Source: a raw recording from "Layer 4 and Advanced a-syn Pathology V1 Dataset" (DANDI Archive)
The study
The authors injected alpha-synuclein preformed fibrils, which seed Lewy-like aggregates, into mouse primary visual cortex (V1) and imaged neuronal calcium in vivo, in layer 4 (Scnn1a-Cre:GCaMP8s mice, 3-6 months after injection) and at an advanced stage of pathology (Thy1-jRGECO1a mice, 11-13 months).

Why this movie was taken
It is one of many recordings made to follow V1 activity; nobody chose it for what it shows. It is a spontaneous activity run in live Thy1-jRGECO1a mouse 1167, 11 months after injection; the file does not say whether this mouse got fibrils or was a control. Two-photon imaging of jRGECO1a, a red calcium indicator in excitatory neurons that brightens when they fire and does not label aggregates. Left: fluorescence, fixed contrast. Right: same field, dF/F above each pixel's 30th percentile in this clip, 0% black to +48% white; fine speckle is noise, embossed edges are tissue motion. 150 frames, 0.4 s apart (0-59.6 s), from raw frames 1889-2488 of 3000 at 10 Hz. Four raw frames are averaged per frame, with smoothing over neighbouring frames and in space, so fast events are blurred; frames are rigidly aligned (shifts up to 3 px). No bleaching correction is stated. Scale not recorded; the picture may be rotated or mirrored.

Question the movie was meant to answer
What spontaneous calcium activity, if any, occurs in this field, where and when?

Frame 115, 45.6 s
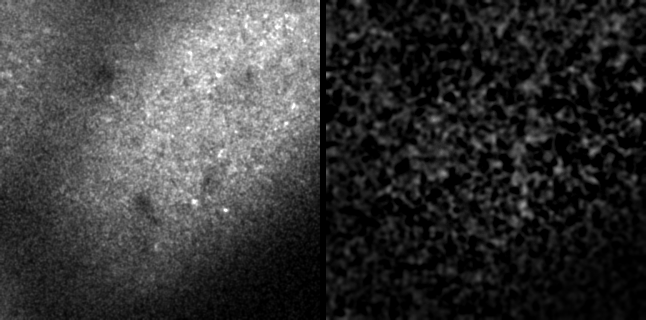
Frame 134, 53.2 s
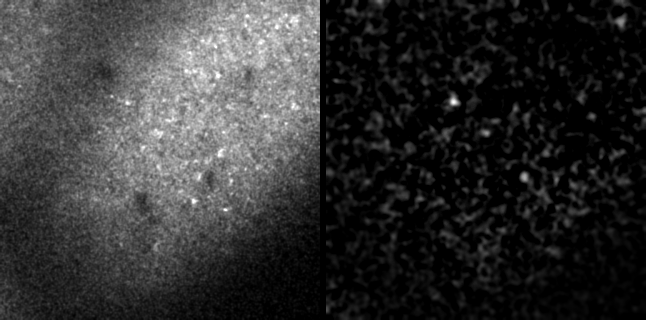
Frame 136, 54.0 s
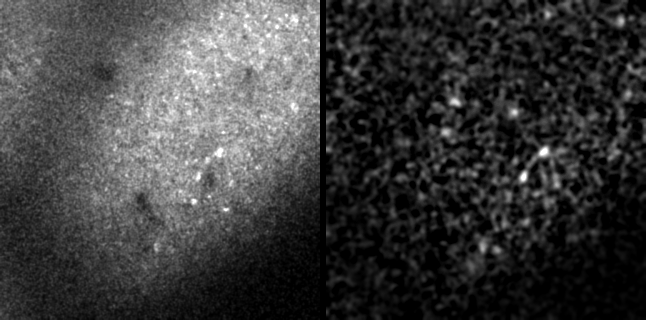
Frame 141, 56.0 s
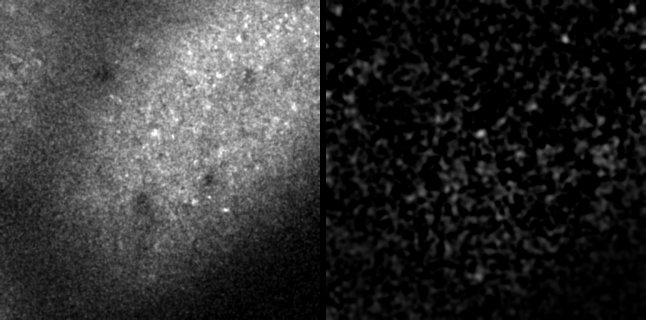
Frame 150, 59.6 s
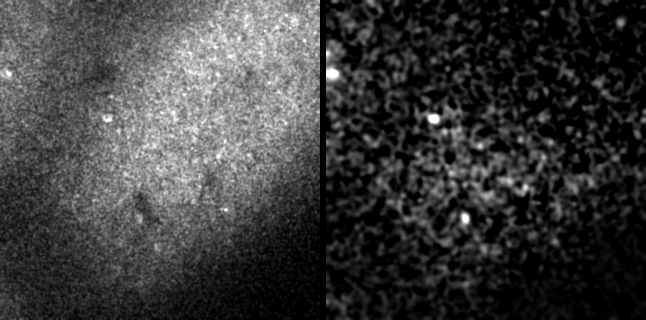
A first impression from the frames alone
A possible distal dendritic element is active seconds before, and once without, the soma it seems to join. Seen: the vessel-side element brightens alone near 50.4 s, returns at 53.2 s, and only then does the ring-like profile saturate (54.0-54.4 s), with a thin curved bridge linking the two. It dims by 54.4 s while the soma is still saturated. Known: a back-propagating spike would reach a nearby dendrite within milliseconds, so it would not light the distal site 0.4-0.8 s early. Inference: local dendritic calcium entry (synaptic or regenerative) may build up before somatic firing. Alternatives are a second neuron under shared input, or a process crossing the plane. The earlier element beside this vessel (8.8-10.0 and 44.8 s) appears slightly offset from this one, so two adjacent units may exist here.

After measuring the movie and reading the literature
Bright spot and nearby neuron mostly fire separately
A small bright spot near a blood vessel lights up once alone and once about 0.4 s before a nearby nerve cell, but it stays dark during that cell's other large event, so it is more likely a separate neighbour than the cell's own branch, although no physical link could be tested.

What the claim needs most, proof that the spot and the soma are one cell, cannot be tested here: there is no z-stack and no raw 10 Hz data. The functional tests that could be run mostly came out against it.

The spot itself is real. A compact element beside the small vessel brightens at 50.0-50.8 s and at 53.2-54.4 s, by 43% and 51% over its surround, with nothing else above z = 4 at that site. Image shifts are at most 0.2 px. In the first event the ring-like soma stays at background. In the second, the element reaches half height 0.34 s before the soma. Noise alone rarely gives such a gap (p = about 0.01), but this is one event, chosen after looking. Four-frame averaging, 1-2-1 smoothing and display clipping could distort a lead of one frame; they would not create the solo event.

If the element were a nearby branch, the soma's own firing should usually reach it. Of six soma peaks, the element clearly joins one, is absent in four and is ambiguous in one, where an offset neighbour is bright. Only one of the four is large, and this is the key test: at 16.0-17.2 s the soma reaches full clipping while the element sits at 9-13%, at an ordinary level for random sites. Its resting contrast is then normal, so it had not grossly left the plane; a small axial shift remains possible. Outside the joint event the correlation is 0.02.

The thin bridge is partly real: at frames 136-137 it is brighter than most random copies of the path (mean p = 0.04, minimum p = 0.007). But its main blob fires without the soma or the element in three of its four peaks, and in the joint event it rises last rather than in between, during a field-wide rise (3% to 10%). The 10.0 and 44.8 s spot is a different unit, as the reader guessed.

Other results limit my reading. A site across from the soma seemed a positive control (correlation 0.42), but lights only in the two large events and falls to -0.05 without them. Solo-and-lead pairs are common, 25 here and 28 across three of four other movies, yet 25 slightly exceeds the shuffled range of 10-23, so neighbours share some timing.

The best account is a separate neighbour joining a local population event slightly early (about 73%, inferred). A process of another cell crossing the soma is about 15%, a locally active dendrite about 8%. Published in vivo work finds dendrite-only events rare in L2/3; spike failure in some branches is described in slices. No source paper was found, and the record does not say whether this mouse received fibrils, so nothing here bears on pathology.

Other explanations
(a) E is a dendrite of S with local calcium entry before the soma fires: about 8%. For: bridge signal, lead of about 0.4 s. Against: E silent in S's other large event; bridge blob active alone in 3 of 4 peaks and last in the joint event; no E-S correlation otherwise. It cannot be excluded: back-propagating spikes can fail in some branches.
(b) E, the bridge and the oblique streak at S are one process of a different cell, passing over or under S: about 15%. For: the signal at S in frames 134-135 looks oblique rather than ring-like. Against: E leads and the bridge lags, and the bridge blob fires alone.
(c) Motion or focus change as the cause: about 2%. Lateral shift <=0.2 px; fine-structure correlation between 41-44 and 134-137 is 0.74, within the 0.68-0.78 range of all windows; E's resting contrast normal at 41-44. A small axial shift is not excluded.
(d) Independently of these, the lead itself may come from noise or display clipping: about 15% (p = about 0.01, n = 1, selected after looking).

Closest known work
PMC6821494 (passages opened), nearest: simultaneous soma and dendrite calcium imaging in mouse motor cortex. Independent events are rare in L2/3 dendrites, more frequent in L5 tufts, and often follow and outlast a global event. Same: the question of dendrite-soma independence. Differs: traced dendrites at 15 Hz; here continuity is not established. What is left as new: nothing established.
PMC6974354 (passages opened): V1 layer 5; almost all distal events also appear in proximal compartments, while at least 40% of somatic transients attenuate along trunk and distal dendrites. Soma-only events are thus normal; distance here is unknown because the scale is not recorded.
PMC8979587 (passages opened): in acute slices of somatosensory cortex, back-propagating spikes fail to evoke calcium influx in some L2/3 branches; this could rescue a dendrite reading of E's silence, but in identified, connected cells.
PMC8643497 (passages opened): fibril-seeded mice show raised spontaneous activity and synchrony in L2/3 neurons; no dendritic timing in the passages read.
PMC6181368 (passages opened): Thy1-jRGECO1a mouse characterisation; indicator background only.

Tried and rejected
Motion (<=0.2 px) and duplicate frames (none) as causes. Gross focus change between the two large S events. Noise as the whole lead (p = about 0.01; n = 1). Fluorescence-panel S trace with local subtraction: display clipping hides even the obvious S events (no z > 4), so that null was not used and the dF/F panel was read instead. P2 as a dependable coupled partner of S: dropped, since the correlation depends on the large events. Matching the field to the same mouse's other clips (failed). Motif counts are only a rough base rate, since timing inside clipped plateaus is unreliable.

